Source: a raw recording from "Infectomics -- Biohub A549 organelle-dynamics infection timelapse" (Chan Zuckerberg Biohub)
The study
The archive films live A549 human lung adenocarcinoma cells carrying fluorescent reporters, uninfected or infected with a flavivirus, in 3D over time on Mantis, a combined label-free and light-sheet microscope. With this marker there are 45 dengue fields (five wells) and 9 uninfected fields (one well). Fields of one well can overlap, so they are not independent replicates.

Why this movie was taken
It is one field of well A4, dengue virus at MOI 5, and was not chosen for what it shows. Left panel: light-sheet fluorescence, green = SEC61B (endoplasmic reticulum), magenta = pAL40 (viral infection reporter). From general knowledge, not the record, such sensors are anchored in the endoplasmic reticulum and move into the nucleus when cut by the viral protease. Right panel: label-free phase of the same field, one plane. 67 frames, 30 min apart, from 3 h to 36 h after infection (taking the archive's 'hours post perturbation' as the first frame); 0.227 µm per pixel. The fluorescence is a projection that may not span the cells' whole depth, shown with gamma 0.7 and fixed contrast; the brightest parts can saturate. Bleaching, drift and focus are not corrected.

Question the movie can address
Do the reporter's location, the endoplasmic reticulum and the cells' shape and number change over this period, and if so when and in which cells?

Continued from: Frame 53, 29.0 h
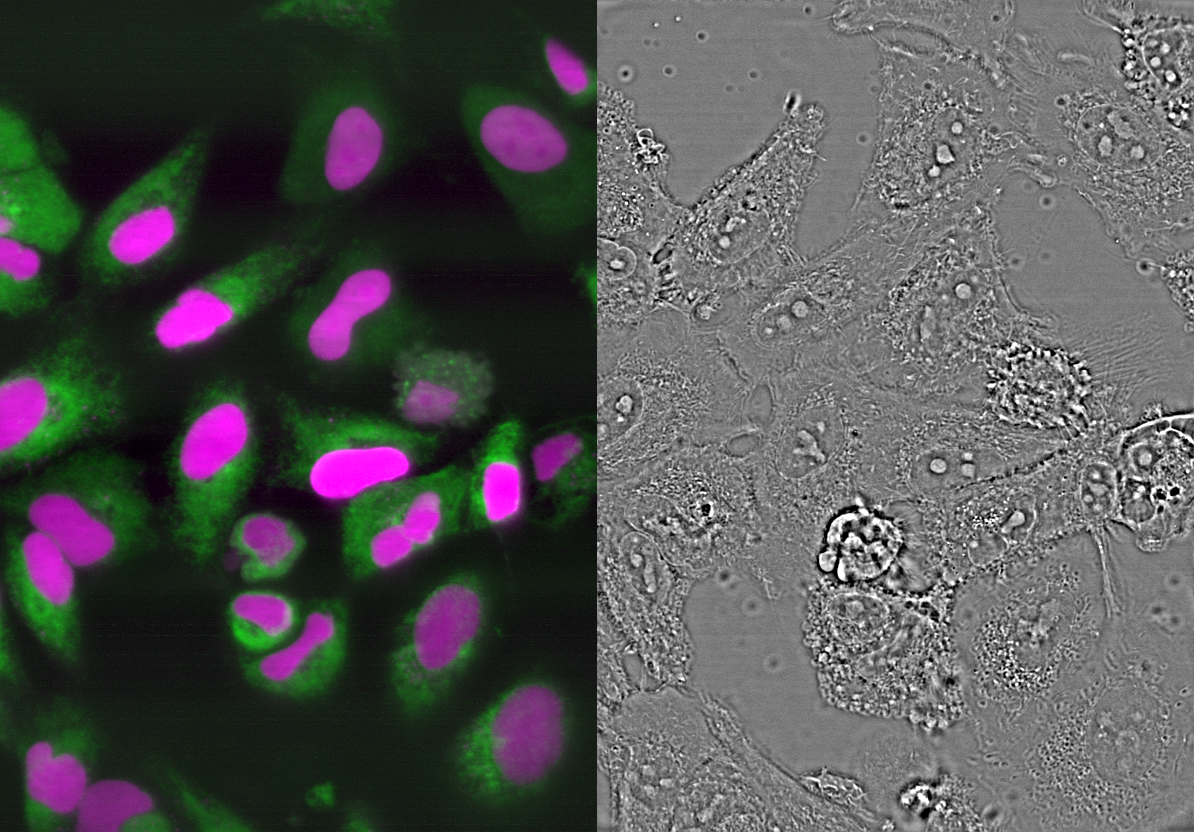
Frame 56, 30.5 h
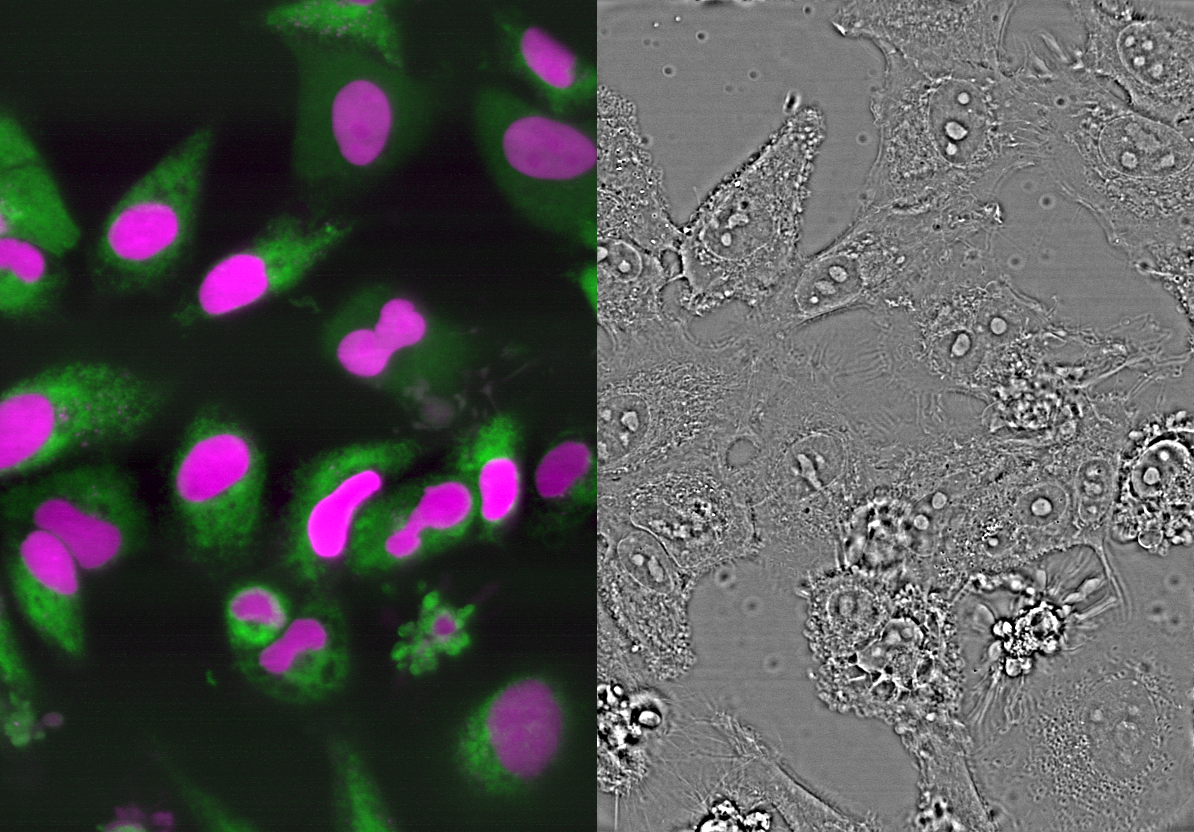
Death is accelerating and now reaches a late responder, so early or bright reporter release is not a requirement for dying. One of the 4.5 h daughters, dim beside most cells but by 28 to 29 h holding about four times more pAL40 in its nucleus than in its cytoplasm, contracts by 29.5 h. It is a rounded nucleus ringed by SEC61B-filled blebs at 30 h, and by 30.5 h keeps only a small condensed pAL40 spot. That sequence looks apoptotic; its sister, with only about a twofold nuclear excess, stays spread. Both bottom-left cells lose their filled nuclei between 29.5 and 30 h, as refractile blebbing bodies appear there. Such clustering fits a late effect of infection. Uninfected fields imaged in the same way show no comparable wave, which argues against illumination alone.

The two cells that collapsed at 29 h lose most of their fluorescence, though phase still shows bodies, so some remains may sit above the projection.

Blebbing is not always terminal: the top-right cell respreads with its nucleus filled. The vacuolated edge cell's balloon gives way to a beaded margin around an intact nucleus, so its swelling was not simply progressive. The upper-central nucleus pinches into two lobes without losing reporter.

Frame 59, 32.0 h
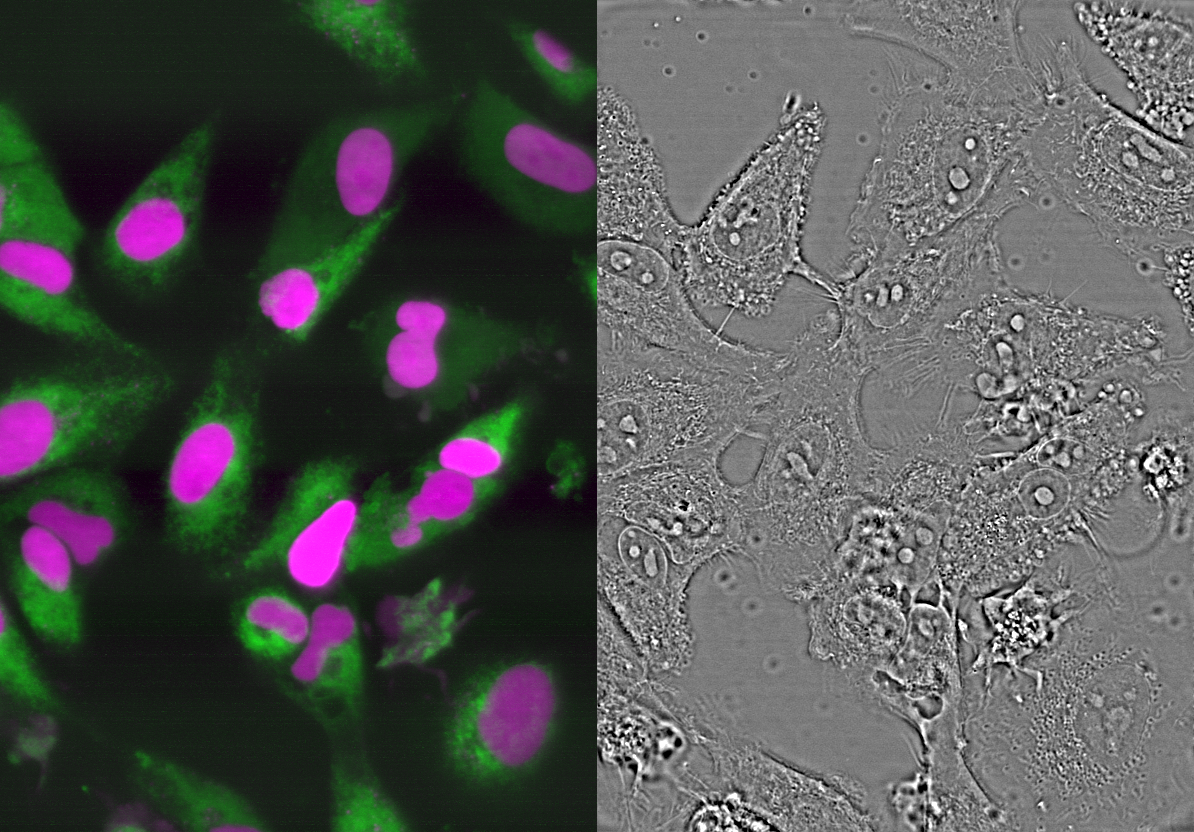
The vacuolated cell at the right edge now dies, so its loss of swelling at 30.5 h was only a reprieve. After about five hours of visible stress, collapse takes under an hour: its nucleus is still filled at 30.5 h, shrinks to a small pAL40 ball by 31 h, and by 31.5 to 32 h SEC61B-positive vesicles and refractile fragments remain. A faint pAL40 haze beside them at 31.5 h, where phase shows a thin rounded membrane, suggests soluble reporter entering a ballooned bleb that excludes ER. Condensation fits apoptosis, perhaps with later membrane failure, but the long vacuolation could reflect ER stress or another route.

The top-right cell develops a beaded margin again as its nucleus narrows, so its recovery may also be temporary. A second migrating cell, the left-hand central daughter born at 11.5 h and among the brightest for reporter, has been crossing toward the upper cells since about 28 h. Its nucleus rounds, then looks uneven at 32 h with SEC61B overlapping one side. Its body stays spread with clear nucleoli, so envelope damage is unproven. The upper-central nucleus remains lobed, and the surviving 4.5 h daughter stays spread.

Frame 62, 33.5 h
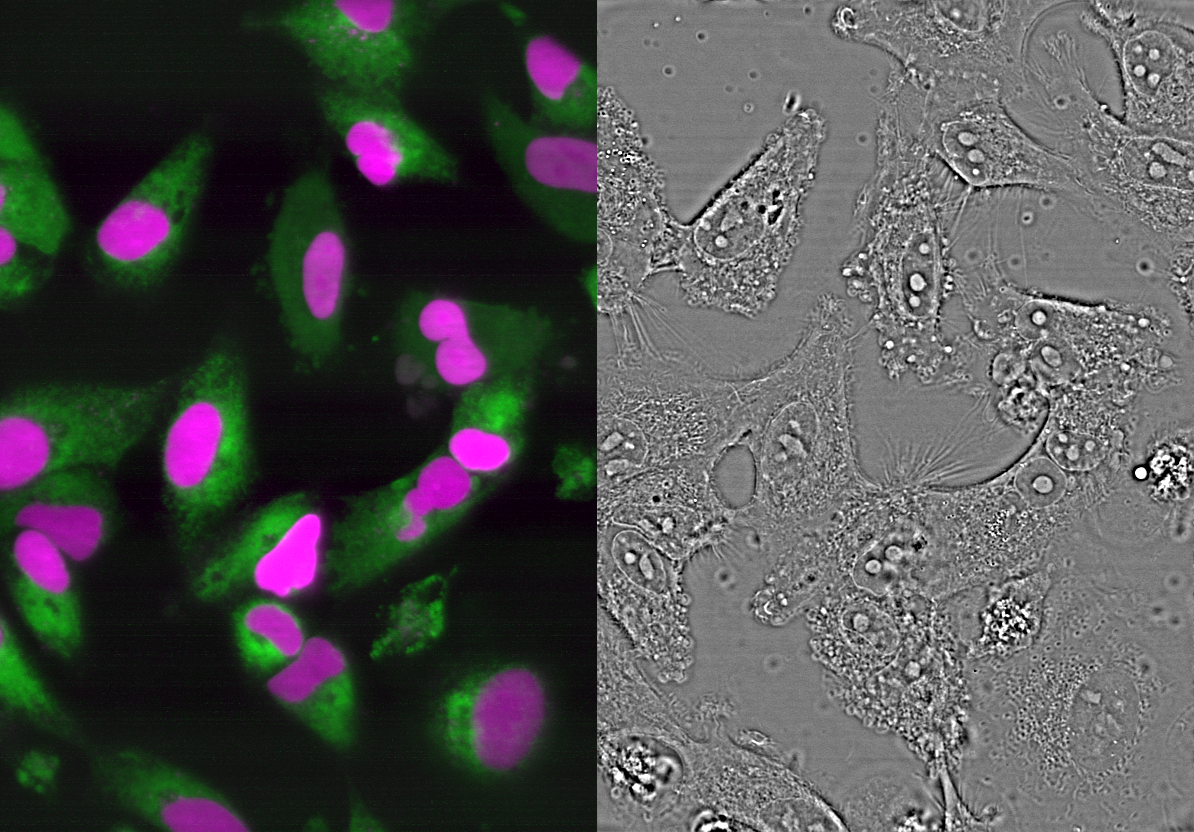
The migrating central daughter shows that strong reporter release still leaves motility working. Between 32.5 and 33 h it squeezes past its SEC61B-dim neighbour, and by 33.5 h it has spread beyond it. Its nucleus is notched and partly overlain by SEC61B but keeps its pAL40, which favours folding around dense ER over the envelope damage I raised at 32 h. The dim neighbour contracts off retraction fibres, blebs by 33 h and then elongates with its nucleus still filled. That could be a response to contact or early stress.

The top-right cell flattens again, so its beaded margin was reversible a second time.

The corpse beside the large, weakly filled cell is still failing. A thin rounded membrane encloses its granules at 32.5 to 33 h, with a pAL40 haze beside the SEC61B fragments. By 33.5 h both membrane and haze have gone, as if a ballooned remnant burst and lost soluble reporter. I see no new death or division.

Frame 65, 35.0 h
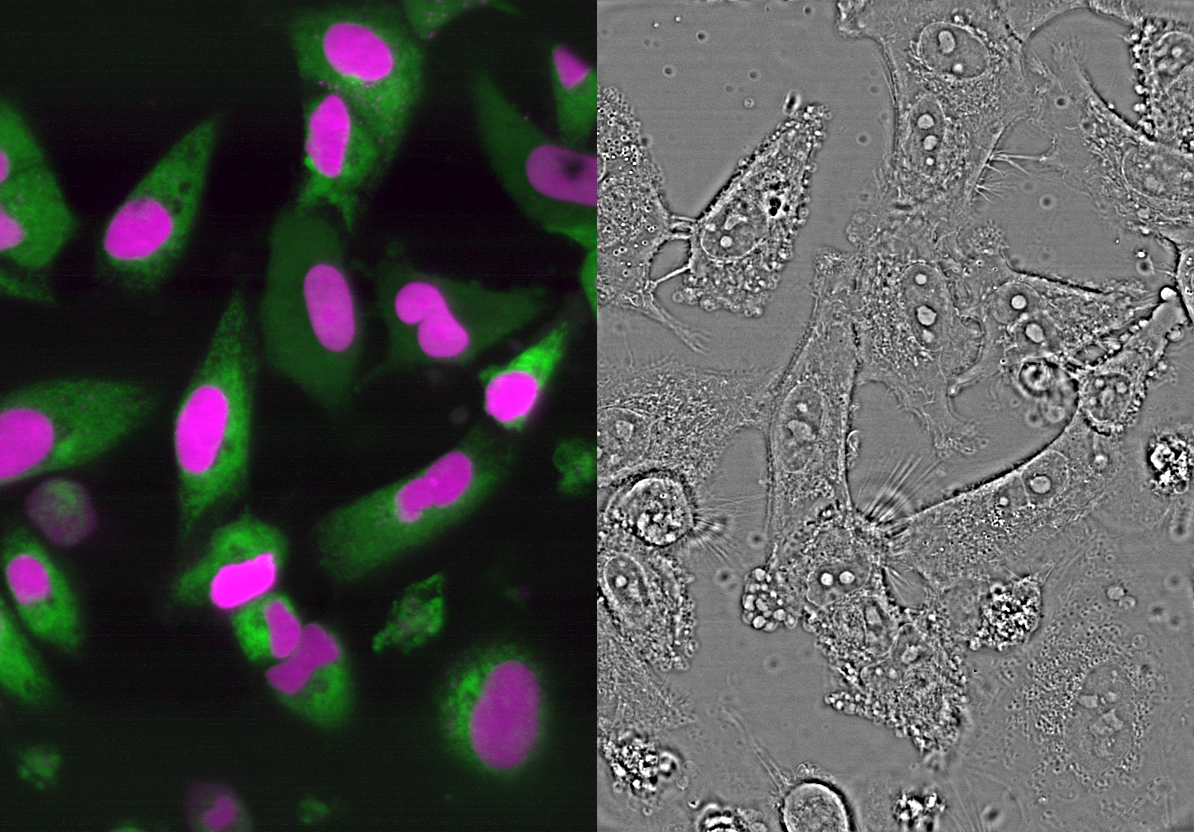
Two more cells round up with a loss of visible nuclear pAL40, while a third reverses its stress. In the left-hand pair, the upper cell pulls back at 34 h, and by 34.5 h it is a ball on retraction fibres with weak pAL40 throughout and SEC61B among it. Mitosis would fit, but so would death with a leaking nucleus; the rounded cell may sit partly above the projection, so two refilled daughters are the test. The bottom-edge cell contracts at 34 h and becomes a smooth, rounded body by 35 h. It keeps a compact pAL40 patch within a haze and little SEC61B. Death would look like this, but so would rounding that lifts most of the cell out of the projected depth, so its fate is open.

The migrating central daughter's SEC61B-dim neighbour respreads with its nucleus filled, so its earlier blebbing was reversible. The migrating daughter's notched nucleus smooths, again favouring folding over damage. The top-right cell blebs for a third time. The brightest right-hand cell separates from its neighbour, blebs and elongates; its nucleus turns angular, then rounds without losing reporter, probably under contractile force.

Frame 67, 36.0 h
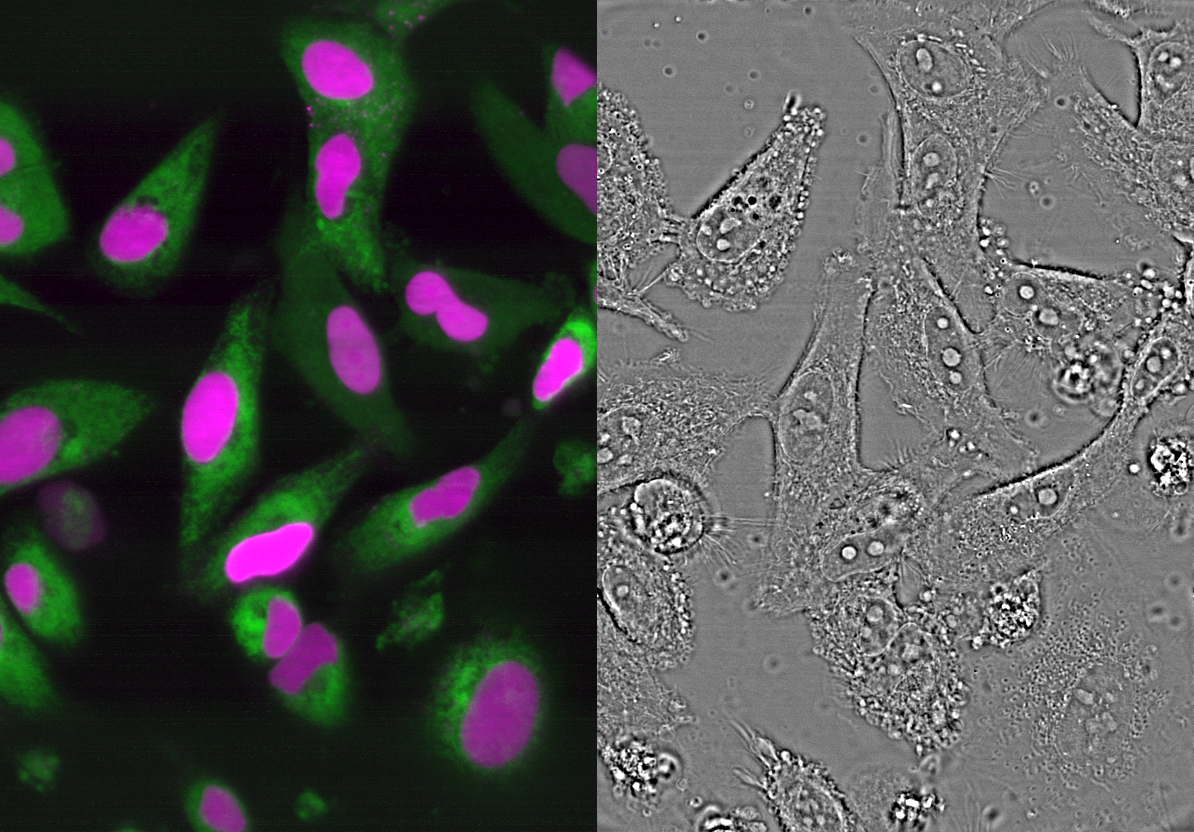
The bottom-edge cell was rounded, not dying: by 35.5 h it is a spindle with a filled nucleus and visible SEC61B, and by 36 h it extends ruffles or retraction fibres. Part of it probably sat above the projection while round. The rounded left-hand cell does the opposite. It stays a granular ball for about 1.5 h, its diffuse pAL40 falls by about 40% from 34.5 h and no daughters appear, which favours death with a leaking nucleus, though mitotic arrest remains possible.

The tapered upper-left cell has carried phase-dark vacuoles since about 32.5 h. By 35.5 h further ones that exclude SEC61B press against its nucleus, which becomes uneven but stays filled. The edge cell looked similar before dying, but the outcome here is open. Blebs subside on the reporter-bright lower-central cell as it spreads, and its nucleus lengthens without losing pAL40.

By 36 h nearly all survivors hold nuclear pAL40 and an extended ER, so reporter release came hours before the scattered deaths. Uninfected fields at this age have reporter-poor nuclei and cells still dividing. That ties release, and probably the late deaths, to virus exposure, though they come from a single well.

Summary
Dengue translates its polyprotein at the ER, and pAL40, if it works like similar sensors, reports the viral protease by moving from ER to nucleus. At 3 h these A549 cells hold pAL40 mainly outside their nuclei, amid a lacy SEC61B network. Nuclear filling starts in two cells near 6 h, spreads through most of the field by 9.5 to 12 h and reaches late responders by 14.5 to 16 h. In three fields of the uninfected well, nuclei stay at about half the cytoplasmic level to 36 h. Mitosis disperses the nuclear reporter, and daughters usually re-import it within about an hour, as a soluble fragment should; a largely uncut cell divides without filling its daughters' nuclei. Most divisions fall between 4 and 16.5 h, with a last one at 22 h. The first two apoptotic-looking deaths, at 17.5 and 20 h, are probably in sisters; more cluster from 29 to 32 h, while some blebbing cells recover. At 36 h most survivors keep filled nuclei and an extended ER.

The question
The movie answers this partly. Reporter relocation is clear: compare 3, 14.5 and 21 h, with the pair born at 4.5 h filling late and unequally. ER change is less certain. In ER-rich areas the reporter falls from about 0.75 to 0.15 of the SEC61B signal, while it stays level in uninfected fields, so pAL40 leaves as SEC61B remains. SEC61B itself does not brighten relative to uninfected fields, although another dengue reporter found a brighter perinuclear ER (PMC9640912). The network breaks up clearly only in dying cells. Cells divide early and die late (29 and 36 h frames), yet migration across the field edges prevents a net count. Rounded cells and raised nuclei can escape the projection, which misled some readings. Two other dengue wells also fill and show late deaths or vacuoles. Uninfected fields do not fill, keep dividing, and I saw no wave of death in them; with one uninfected well this supports a viral cause without measuring how often cells die.

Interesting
1. Release begins near 6 h, slightly before the 8 h reported for a similar dengue reporter in other cells (PMC9640912), and the 4.5 h sisters later differ in timing. Variable viral entry or protease build-up could explain the spread. I am confident of the timing and that it goes with virus exposure, less so that protease alone sets it. A protease inhibitor and an uncleavable sensor would test it.

2. Nuclei bend around SEC61B-rich zones, as in the square cell and its lower daughter, without losing reporter for good. Viral membranes could do this, but uninfected cells also show dented nuclei beside dense SEC61B, so a crowded centrosomal region may be enough. I am fairly sure of the bending, unsure of its origin. Full-depth stacks with dsRNA, NS3 and centrosome staining would help.

3. Division fades before deaths cluster, but death does not track reporter brightness: a dim, late-responding 4.5 h daughter dies with its nucleus about fourfold enriched, while brighter cells survive. Infection may slow the cycle and kill through another variable, such as ER stress. Uninfected fields imaged the same way divide past 33 h, which argues against light damage alone, but another dengue field still had mitoses near 24 h. Confidence is low, given few cells. Cell-cycle, caspase and ER-stress reporters across all wells would test it.

